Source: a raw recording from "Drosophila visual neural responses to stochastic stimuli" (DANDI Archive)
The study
The authors image neurons of the motion-detection circuit in the optic lobe of living fruit flies during visual stimulation. They alter ion channel expression in single cell types to ask how input timing relates to the speed tuning of the direction-selective T4 and T5 cells. CT1 is an inhibitory amacrine cell that provides input to T4.

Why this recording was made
It is one of many in the collection, from a female fly labelled CT1_GC6f, a control with no manipulation listed; other flies carry RNAi against the calcium channel cacophony in CT1. The single panel shows two-photon fluorescence (930 nm excitation) of GCaMP6f in CT1, brighter when calcium rises. The clip covers 0 to 59.69 s in 195 frames, about 0.31 s apart, each averaging 4 raw frames (5431-6210 of 11577). Times assume the stated 13 Hz; the series header says 3 Hz, taken to be an error. Stimulus content and times during the clip are not stored, and scale is not recorded. Stored frames appear already motion-corrected, so jumps or black margins may occur; bleaching is uncorrected. Contrast is fixed, with 1 px smoothing and 2x enlargement; orientation may be rotated or mirrored. Horizontal stripes or uniform flicker are probably stray stimulus light. The clip was not chosen for its content and may be uneventful.

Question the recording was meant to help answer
How does CT1 calcium vary over time and across the imaged region during a visual stimulus session in a control fly?

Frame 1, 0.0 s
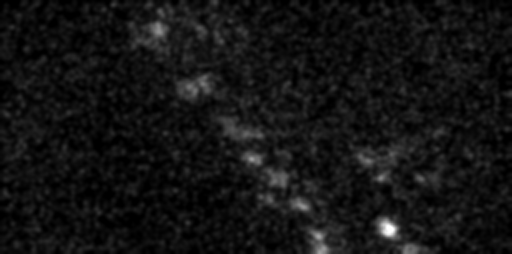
CT1 is a single GABAergic amacrine cell that tiles each optic lobe. In other work it places a terminal in nearly every column of medulla layer M10, where T4 dendrites lie, and of lobula layer Lo1, where T5 dendrites lie. Thin neurites leave these terminals largely isolated electrically, so one neuron can act as many local units: medulla terminals respond mainly to brightening, driven by columnar cells such as Mi1, and lobula terminals to darkening through Tm inputs. Calcium entering a terminal should promote GABA release, and the timing of that inhibition helps T4 suppress motion in the non-preferred direction. This control fly supplies the normal calcium dynamics against which cacophony knockdown can be compared.

At the start, GCaMP6f reports weak, patchy signal: a chain of separate spots crosses the field, as expected of a terminal layer cut in cross-section, and a second, sparser group lies beside it. These may be the two CT1 layers or two parts of one arbor; the frame cannot decide. One terminal-sized spot in the sparser group far outshines the rest, either because its calcium is high or because it holds more indicator or sits better in focus. The gaps may be dim terminals or tissue outside the focal plane, so one frame gives no response yet.

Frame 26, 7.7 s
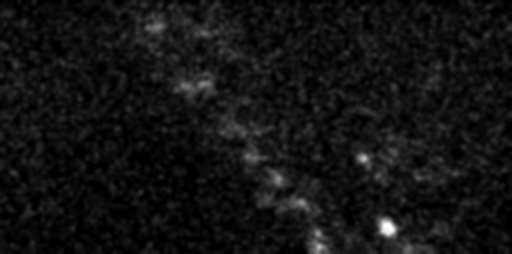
CT1 shows no strong calcium response over these eight seconds: the same terminals stay dimly visible in the same places, and nothing lifts both groups together. The chain does drift, however. Its terminals average about 10% less signal after 3.4 s than in the first three seconds, with a brief shared low at 4.9 s, while the sparse group does not follow. A slightly weakening common drive to the chain could cause this, but the change is too small to separate from slow focus drift or early bleaching. Local responses remain possible, because averaging over 0.31 s would blunt rapid modulation by a flickering or moving pattern, and neighbouring terminals driven at different phases would not brighten together.

The outstanding spot stays bright throughout. GCaMP6f signals usually decay within about a second, so one brief calcium event just before the clip cannot explain it. More likely this part of CT1 holds more indicator or more membrane in focus, though steadily raised calcium would look the same. A smaller spot in the same sparse group looks sharper now, but it has gone up and down between samples, so photon noise or slight focus shifts are enough to explain it.

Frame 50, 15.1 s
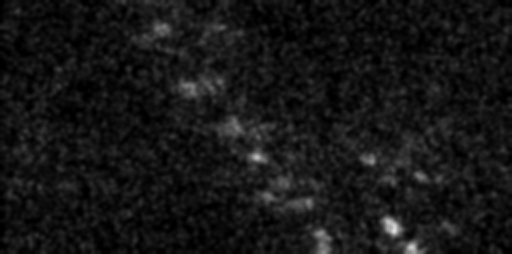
CT1's chain now shows its first strong coordinated change. Its terminals rise together by about 40% between 8.3 and 12.6 s, fall by about 40% to 13.8 and 14.2 s, and are back near their usual level by 15.1 s, while the two main spots of the sparser group hold their signal. Photon noise would not move so many terminals at once, and stray light or a loss of excitation would have affected both groups. The terminals dim while keeping their places and much of their shape, and no unusual sideways shift accompanies the fall. A shared change in calcium is therefore the likelier cause, as when a common visual drive strengthens and then weakens, and a drop within about a second is compatible with GCaMP6f decay. Because CT1 terminals act largely independently in other work (PMC7069908), a shared change suggests inputs driven together. A slow depth change confined to the chain is not fully excluded, and the stimulus is unknown.

The latest change in the sparse group is probably movement: the outstanding spot weakens and changes shape as its neighbour brightens, and terminals in both groups shift slightly the same way. That favours focus and indicator content as part of the reason that spot stood out.

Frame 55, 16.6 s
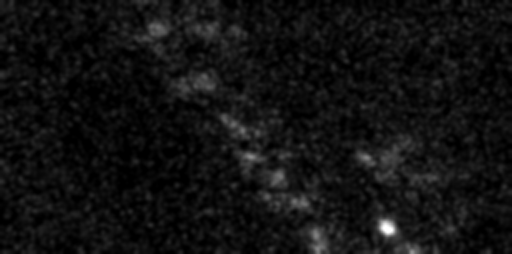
The outstanding CT1 terminal regains its compact shape and full brightness within about 0.6 s and then holds it to 16.6 s, while the neighbour that had brightened at 15.1 s fades by the next sample. This reversal supports the earlier reading of movement: a small displacement of the brain, perhaps from the fly's own muscles, probably carried one terminal partly out of the focal plane and another into it, then relaxed. Opposite calcium changes in two neighbouring terminals could look similar, but would not readily explain the change of shape or the slight common shift. The steady signal afterwards again fits a terminal rich in indicator, or one with lasting high calcium, rather than a brief transient.

The chain shows no second shared dip or rise and stays close to its usual level. Its terminals flicker individually, and a small spot in the sparse group peaks only at 15.7 s, so neither counts as a response. The earlier dip remains isolated so far. The displacement came after the chain had already recovered, and it does not dim the chain, so it does not explain that dip.

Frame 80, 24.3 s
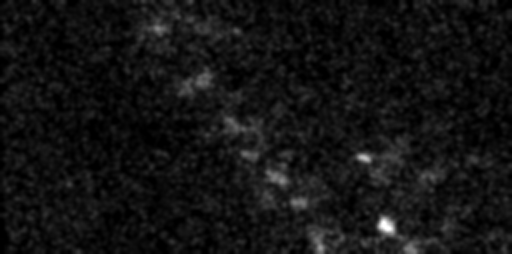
CT1's chain shows a brief shared change near the end of this interval. Upper, middle and lower terminals rise together at 23.1 s, fall by about a third to 24.0 s and partly recover by 24.3 s, while the sparse group does not dim with them. As at 13.8 s, a shared fall in calcium could produce this, but it is smaller and lasts only a few samples. Earlier, one chain terminal brightens at 20.3 s while most keep their usual flicker.

The small terminal of the sparse group shows no sustained local response. It is bright and compact at 20.3 s, but it had been equally bright at 18.2 s, and it smears and loses more than half its peak by 20.9 s before returning. It is bright again from 23.7 to 24.3 s. Its brightness at one sample says almost nothing about the next, and it dims when its shape spreads, so repeated small changes of focus explain it better than sustained excitation. The outstanding terminal remains bright, although near-saturated display could hide modest changes there.

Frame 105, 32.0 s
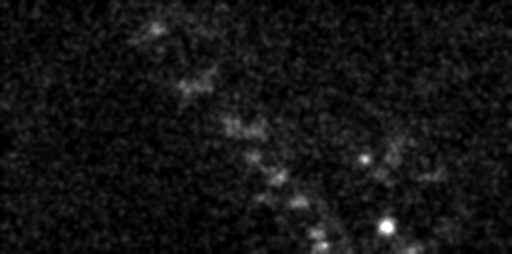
CT1's chain brightens modestly and stays brighter for the rest of this interval. Its terminals average a low signal from 24.6 to 28.6 s, step up by 28.9 s and remain on average nearly a fifth higher to 32.0 s, while the sparse and outstanding terminals show no matching rise. The change spans the chain and outlasts several small movements, so a weak, sustained rise in calcium under a shared drive is the likelier cause. Slow refocusing of the chain alone could look similar, and the step coincides with one of the larger sideways shifts.

The sparse group is probably displaced several times. At 26.8 s the small terminal becomes a faint, stretched streak, the outstanding terminal and several chain terminals shift slightly in the same direction, and the terminal beside the outstanding one brightens. Calcium loss could dim the small terminal, but would not stretch it or move its neighbours. It is bright and compact at 28.6, 30.8 and 32.0 s and dim in between, and the neighbour flares again at 31.4 s. Rapid reversals of this kind favour repeated movement over a slow return to focus or renewed local calcium entry.

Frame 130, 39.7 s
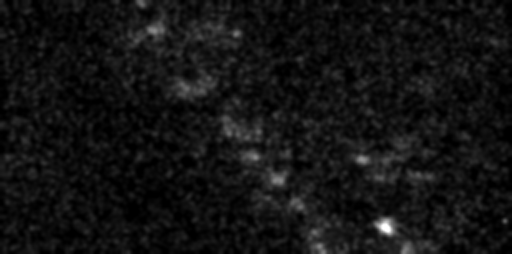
CT1's chain reaches a shared peak at 32.6 s and then declines, so the brightening present at 32.0 s behaves like a rise lasting several seconds and ending here. Its terminals average about 30% less by 36.3 to 36.6 s and regain part of this near 39 s, while the sparse group stays level. Falling calcium as a common drive weakens would fit. Bleaching would not reverse this way, but a slow depth change restricted to the chain remains possible.

Brief movement continues alongside. At 33.2 s the small terminal in the sparse group spreads into a faint patch while the terminal beside the outstanding one brightens, the same combination as at 15.1 and 26.8 s. It reverses by the next sample, and the chain does not dim with it. By 34.2 s the small terminal is as bright and compact as at 32.0 s, so it carries no lasting loss. At 37.2 s the small and outstanding terminals both stretch along the same diagonal, which suggests motion within the averaged sample, not calcium entry. The brain is probably being displaced repeatedly, perhaps by the fly's muscles, on a shorter time scale than the chain's rise and fall.

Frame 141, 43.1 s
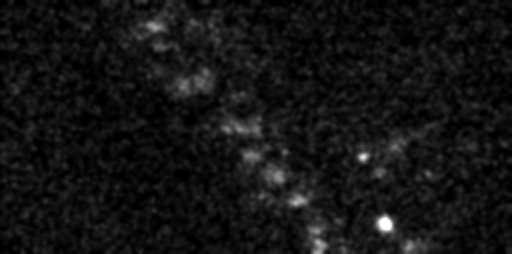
CT1's chain rises along its length, probably because calcium enters many of its terminals together. The average climbs by about a third from 40.0 to 43.1 s: the lower and middle terminals are already strong at 42.8 s, and the upper ones follow by 43.1 s. At 42.8 s the small terminal of the sparse group is still drawn out, so the chain brightens without waiting for that group to refocus. A common visual drive could produce this rise, but without stimulus times the link cannot be made, and a slow change in depth at the chain remains possible.

The sparse group changes mainly through movement. The small terminal is drawn out diagonally at 40.3 and 41.8 s, nearly lost at 41.5 s, and compact and bright at 43.1 s, when the outstanding terminal has also rounded up after distorting at 41.8 s. A thin, faint process, probably a neurite, shows beside the sparse group, as expected if the focal plane now cuts it better. At 40.3 s the small terminal stretches while the outstanding one stays round, so lateral motion blur alone does not explain it; a tilt exposing an attached process may contribute.

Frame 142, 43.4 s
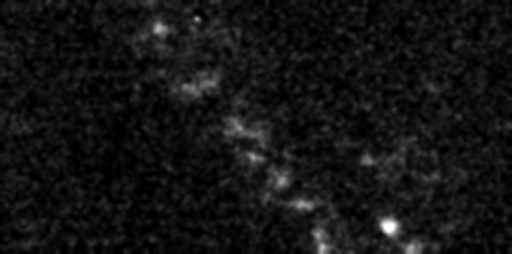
The brain has probably been displaced again, yet CT1's chain keeps its raised signal through it. Within one 0.31 s sample, the chain, the small terminal and the outstanding terminal all shift slightly in the same direction and by a similar amount, as expected if the whole piece of brain moves. The small terminal loses about half its peak brightness, and the thin probable neurite and the faint spot near it fade as well. A slight change in depth would remove such thin structures first.

GCaMP6f could partly decay in this time, so falling calcium in the small terminal may contribute, but it would not explain the common shift. The chain's average is almost unchanged from 43.1 s. A displacement large enough to take the small terminal out of focus therefore does not by itself dim or brighten the chain, which favours calcium over refocusing as the reason the chain had risen.

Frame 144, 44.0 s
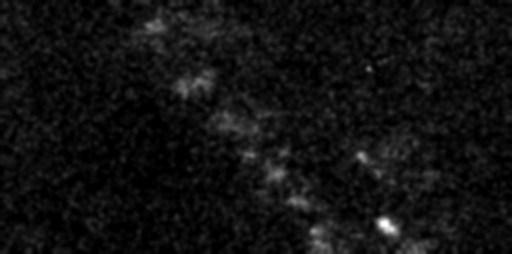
CT1's chain begins to lose its raised signal, falling by about a fifth between 43.4 and 44.0 s, with the middle and lower terminals leading and the upper ones still bright. Some GCaMP6f decay is expected over 0.6 s, so a calcium fall that starts in part of the chain would fit. Uneven defocusing could look similar, because movement is clear in the same samples.

At 43.7 s the chain stays almost in place while the small terminal of the sparse group is drawn out diagonally. Only by 44.0 s do the chain and the small terminal shift together in one direction, while the outstanding terminal elongates. The changed shapes in the sparse group need a displacement in depth as well as sideways, since a fall in calcium would not stretch a terminal. One chain terminal broadens at 43.7 s and shrinks by 44.0 s, too briefly to separate from refocusing or noise. The small terminal regains some brightness with a faint tail, supporting the earlier suggestion that an attached process enters the focal plane.

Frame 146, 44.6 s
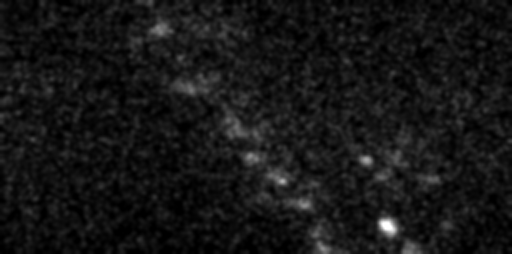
CT1's chain completes its fall at 44.3 s, when the upper terminals lose the brightness they still held at 44.0 s, and it is back near its usual level by 44.6 s. The whole decline has therefore taken about a second from the lower and middle terminals to the upper ones. A shared calcium signal decaying slightly later at one end would fit, and so would uneven refocusing across a tilted layer, so this order alone does not decide the cause.

The sparse group meanwhile settles after the displacement at 44.0 s. By 44.3 s the outstanding terminal has lost its elongated end and the small terminal most of its tail. By 44.6 s the small terminal and several chain terminals shift slightly together, opposite to the movement at 44.0 s, and the small and outstanding terminals are compact. The spot beside the outstanding one also tightens, and some lower chain terminals gain sharper centres. The chain reaches its low while the sparse group is already compact, so the two groups do not change in step.

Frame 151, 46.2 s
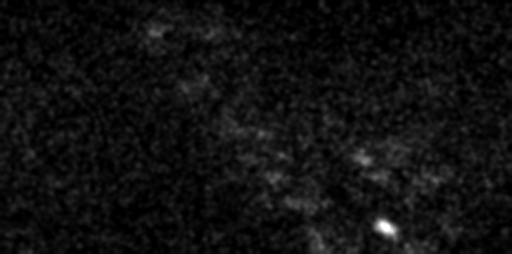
CT1's chain fades together while the sparse group largely keeps its signal, the deepest dip so far and a repeat of the one near 14 s. The chain is still distinct at 45.2 s, weakens at 45.5 s, and by 46.2 s has lost nearly half its average signal, with upper, middle and lower terminals all falling. The drop takes about a second, as expected for GCaMP6f decay when calcium falls, so a common drive to these terminals probably weakens. If so, CT1 should briefly release less GABA across these columns.

Some movement is present: the outstanding terminal elongates at 45.8 and 46.2 s and the small terminal broadens. But similar distortions have occurred without dimming the chain, the sideways shift now is small, and defocusing would not be expected to dim the whole chain so evenly. The faint look of the terminals is mostly loss of brightness, not spreading. The persistence of the sparse group and the outstanding terminal argues against a general loss of excitation or bleaching. A depth change confined to the chain remains possible.

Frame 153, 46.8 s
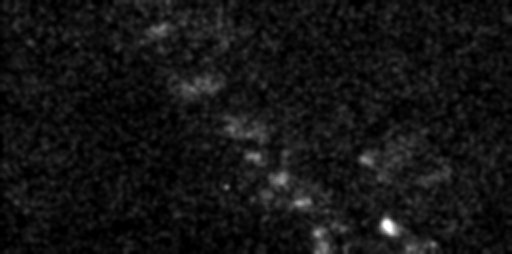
CT1's chain recovers within about 0.6 s, regaining all of its lost signal by 46.8 s. Upper, middle and lower terminals rise together, so calcium probably re-enters many terminals at once as a shared drive returns. GCaMP6f can rise this fast. The upper terminals lag slightly at 46.5 s but have caught up by 46.8 s.

Movement does not match this recovery well. At 46.5 s the small and outstanding terminals become compact while the chain is still dim. At 46.8 s both groups shift sideways and the small terminal and its faint attached structure weaken, yet the chain goes on brightening. Lower terminals look more distinct as they brighten, which refocusing could also produce, so a tilt that brings the chain into the focal plane as the sparse group leaves it is not fully excluded. The sparse group shows no matching rise, which argues against stray light or restored excitation.

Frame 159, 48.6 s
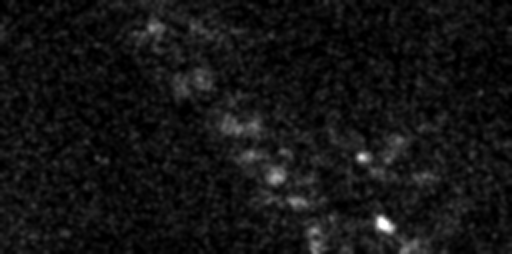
CT1's chain overshoots its usual level and then decays, as a transient calcium rise would. The whole chain reaches about twice its 46.2 s signal by 47.1 s, holds this to 47.7 s, and falls by about a fifth to 48.3 s. At 48.6 s it is still near that lower level although the sparse group is sharply focused again, so loss of focus alone does not explain the decay. A rebound of calcium after the brief fall, driven by inputs common to these terminals, is the likelier reading.

A displacement overlaps the decay. By 48.0 s the small terminal has almost vanished and two lower chain terminals are diffuse, while both groups shift slightly in the same direction. By 48.6 s the shift has reversed, the small terminal is compact and bright, and one lower chain terminal has rounded up again. Sideways shifts peak near 43.7, 44.6, 45.5, 46.8 and 48.0 s, roughly 1 s apart, which suggests repeated body movement. The chain's dip and rebound last longer and do not follow this spacing.

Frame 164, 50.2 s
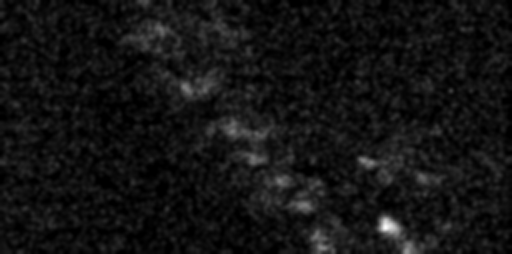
CT1's terminals are displaced again by 50.2 s, with no calcium rise shared along the chain, whose average stays close to its usual level. Between 49.8 and 50.2 s the small terminal, the outstanding terminal and several lower chain terminals shift slightly in the same direction. The small terminal stretches, the outstanding one broadens and weakens, and the lower chain terminals become diffuse. The chain as a whole loses only a few per cent of its signal, which shows how little such a displacement alone dims it.

A smaller disturbance comes first. The small terminal dims and narrows at 48.9 s while nearby chain terminals stay compact; those blur at 49.2 s and partly sharpen by 49.5 s. Falling local calcium could contribute to the early dimming, but the changed shape favours focus. Sideways shifts near 48.0, 49.2 and 50.2 s continue the spacing of roughly 1 s, supporting repeated body movement, although its source is not visible.

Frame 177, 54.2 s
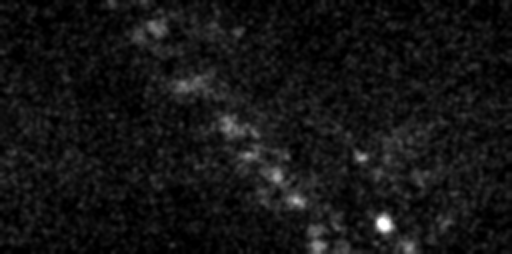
CT1's chain rises slowly again while the sparse group keeps moving in and out of focus. The chain is low at 50.8 and 51.1 s, climbs by 52.0 s and is nearly 40% higher at 54.2 s, with upper, middle and lower terminals all gaining. A shared increase in calcium lasting several seconds would fit, though no stimulus time can be tied to it. The first step at 51.4 to 52.0 s occurs as the small terminal fades, so tilt could contribute there, but the chain stays raised after the small terminal returns at 52.9 s.

In the sparse group, the small and outstanding terminals are compact at 50.8 s, when the chain is at its lowest, and a faint branching structure, probably neurites, appears beside the small one. At 52.0 to 52.3 s the small terminal and this structure fade and the outstanding terminal then elongates; all reverse by 52.9 s. The small terminal dims again at 53.8 s and partly recovers by 54.2 s. These reversals, with small common shifts, point to movement in depth, and they run faster than the chain's rise.

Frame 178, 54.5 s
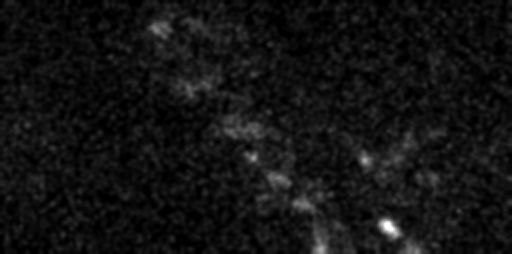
CT1's chain loses about a sixth of its signal within this single 0.31 s sample, so the rise seen at 54.2 s stops here. Upper, middle and lower terminals fall by similar fractions. GCaMP6f can partly decay in this time, so falling calcium may be responsible, but a clear displacement occurs in the same sample and its share cannot be separated yet.

The two lower terminals that were distinct at 54.2 s become dimmer patches, while they, the small terminal and the outstanding terminal all shift slightly in the same direction. The outstanding terminal elongates along the diagonal, and the faint branching structure beside the small terminal, probably neurites, becomes clearer. Tilt or a depth change would bring such fine processes into the focal plane and could soften the lower chain. It would be less likely to dim the chain evenly along its whole length. The small terminal keeps its signal, which argues against a loss of excitation. Whether the chain stays low once focus returns would help separate the two causes.

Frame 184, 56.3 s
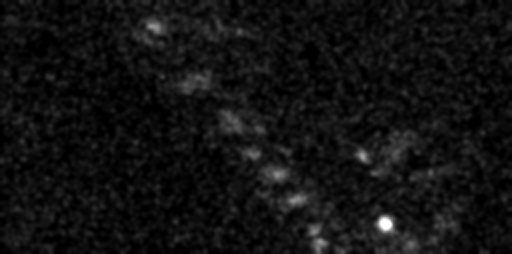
CT1's chain stays below its 54.2 s level through this interval even when focus returns, so its decline is probably a shared fall in calcium more than a loss of focus. The average drops to about two thirds of the 54.2 s value by 56.0 s and regains only part of this at 56.3 s, when most of the chain looks sharper. At 55.1 and 55.4 s the small terminal is compact and bright, yet the chain has not recovered. Bleaching is unlikely to act this fast.

The sparse group is disturbed twice. The small terminal stretches at 54.8 s and is compact at 55.1 to 55.4 s, when one lower chain terminal brightens. At 55.7 s the small terminal nearly vanishes and the lower chain blurs. The small terminal returns by 56.0 s, and the outstanding one is round at 56.3 s. Both groups shift slightly together in these samples, so movement explains the reshaping. The probable neurites now appear alongside a sharp chain, so the two do not simply trade places in focus.

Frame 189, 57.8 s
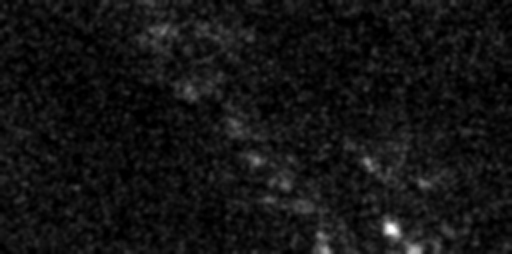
CT1's chain settles into a sustained low, about a fifth below its usual level, and stays there in every sample from 56.6 to 57.8 s. The sparse group, by contrast, goes through bright and dim states. A lasting change that ignores these movements is better explained by lower calcium along the chain, as when a common drive is weak, than by repeated defocusing. A steady depth offset limited to the chain could also hold it low, so this remains probable, not certain.

The small terminal is compact and bright at 56.6 s, smears at 57.2 s and partly returns at 57.5 s, when two lower chain terminals gain a little. The outstanding terminal elongates at 57.2 s. By 57.8 s both groups shift together in the same direction and the outstanding terminal weakens as the one beside it brightens, the combination seen in earlier displacements, yet the chain's average does not change. One chain terminal keeps a bright point at 57.2 s while its neighbours are dim, too briefly to count as local calcium entry.

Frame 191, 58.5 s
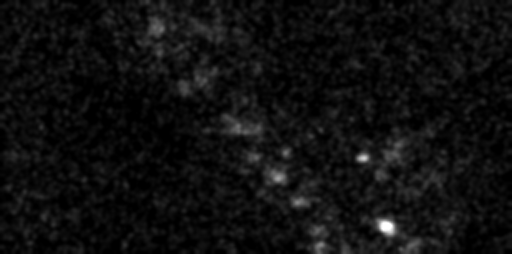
CT1's chain stays low as the brain moves back, so returning focus in the sparse group does not restore the chain's signal. Both groups shift back together at 58.2 s, reversing the displacement at 57.8 s, while the small terminal is still smeared. At 58.5 s the small terminal becomes compact and bright and the terminal beside the outstanding one fades. Because the sideways shift reverses mostly before the small terminal sharpens, depth or tilt probably recovers slightly later.

The chain's average is the same in these two samples as at 57.8 s. Two lower chain terminals gain distinct centres at 58.5 s, but the upper and middle chain stays dim, so there is no shared calcium rise. This separation supports two processes: movement, which reshapes the sparse group within a sample or two, and a slower low state along the chain, probably low calcium. Faint structures beside the small terminal, probably neurites, become clearer alongside these lower terminals, as at 56.3 s.

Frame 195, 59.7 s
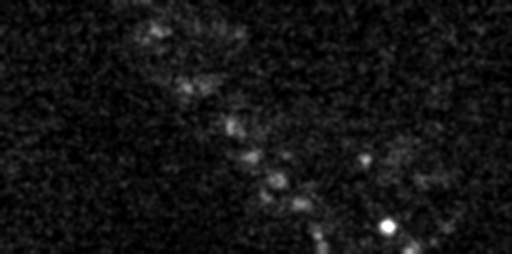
CT1's chain ends its low period with a shared rise, most likely calcium entering many terminals together. It is still low at 58.8 and 59.1 s, jumps by 59.4 s and is over 40% higher at 59.7 s, with upper, middle and lower terminals gaining; only the lowest spot, at the edge of the field, rises little. GCaMP6f can brighten this fast. The middle chain also draws in to distinct terminals and the upper chain gains sharper centres, so refocusing may add to the rise. The clip ends before any decay could test this.

The sparse group does not share the rise. The small terminal dims and stretches diagonally at 58.8 s while the outstanding one stays compact, and at 59.7 s the small terminal is round but dimmer than at 58.5 s.

Over the minute, movement explains most changes in the sparse group of this control CT1. The chain's shared rises and falls are slower, do not follow the displacements, and are probably calcium, reflecting inputs driven together. Their relation to the visual stimulus remains unknown, and proving calcium would need stimulus times and a calcium-independent reference.

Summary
CT1 is a GABAergic amacrine neuron whose terminals, in other work, act as largely separate local units (PMC7069908): calcium entry in each probably drives GABA release that sharpens T4 direction selectivity. Here GCaMP6f showed a chain of terminals beside a sparser group; whether these are two layers or parts of one arbor remains unresolved.

The chain rose and fell together, probably through shared changes in calcium. It peaked at 12.6 s and dipped at 13.8 to 14.2 s, was raised from about 29 to 34 s and at 43.1 s, lost nearly half its signal by 46.2 s, doubled from that low by 47.1 s, rose again to 54.2 s, stayed low from 56.6 to 59.1 s and was rising when the clip ended. The sparse group did not share these changes. There, one spot stayed brightest for the whole minute, and a smaller one flickered between compact and smeared from the start, because the brain moved repeatedly.

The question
The movie answers this in part. Across space, CT1's signal is uneven but stable in layout, with one spot far brighter than the rest; resting calcium, indicator content and focus could all cause that. Over time, two kinds of change separate. Sideways shifts and altered shapes, as at 15.1, 26.8, 44.0 and 57.8 s, come and go within a sample or two and dominate the sparse group. The chain's changes span its length, persist for about a second or longer, keep the terminals' shapes largely intact and do not follow the displacements, so calcium is the likelier cause. A slow depth change confined to the chain is not excluded. Local responses, or ones cancelled by 0.31 s averaging, remain possible. Without stimulus times, the movie cannot show whether CT1 followed the stimulus.

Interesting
1. The chain's terminals change together although CT1 terminals are thought to be electrically separate. Columnar inputs driven together by a broad stimulus could explain it, as could a behavioural-state signal or slow tilt. I favour shared input, with moderate confidence. Stimulus times, a co-expressed red fluorophore and volumetric imaging would test this, and cacophony knockdown would show whether that channel carries the signal.

2. The tissue moves repeatedly, with sideways shifts about every 1.1 s, clearest in the second half, while the sparse group's brightness varies about every 2.1 s. Body muscles could be moving the brain. I am fairly sure of movement, but unsure of its source. Filming the proboscis and legs during imaging, or immobilising muscles, would test this.

3. One spot stays bright for a minute without following the chain. It may be a terminal rich in indicator or one of the long neurites that connect CT1's columnar modules (PMC6338461), cut end-on; another control fly shows two similar bright bodies beside its chain. Persistently high calcium is possible, but display saturation hides modest changes. I favour structure or indicator, with moderate confidence. A depth stack and tracing would decide.

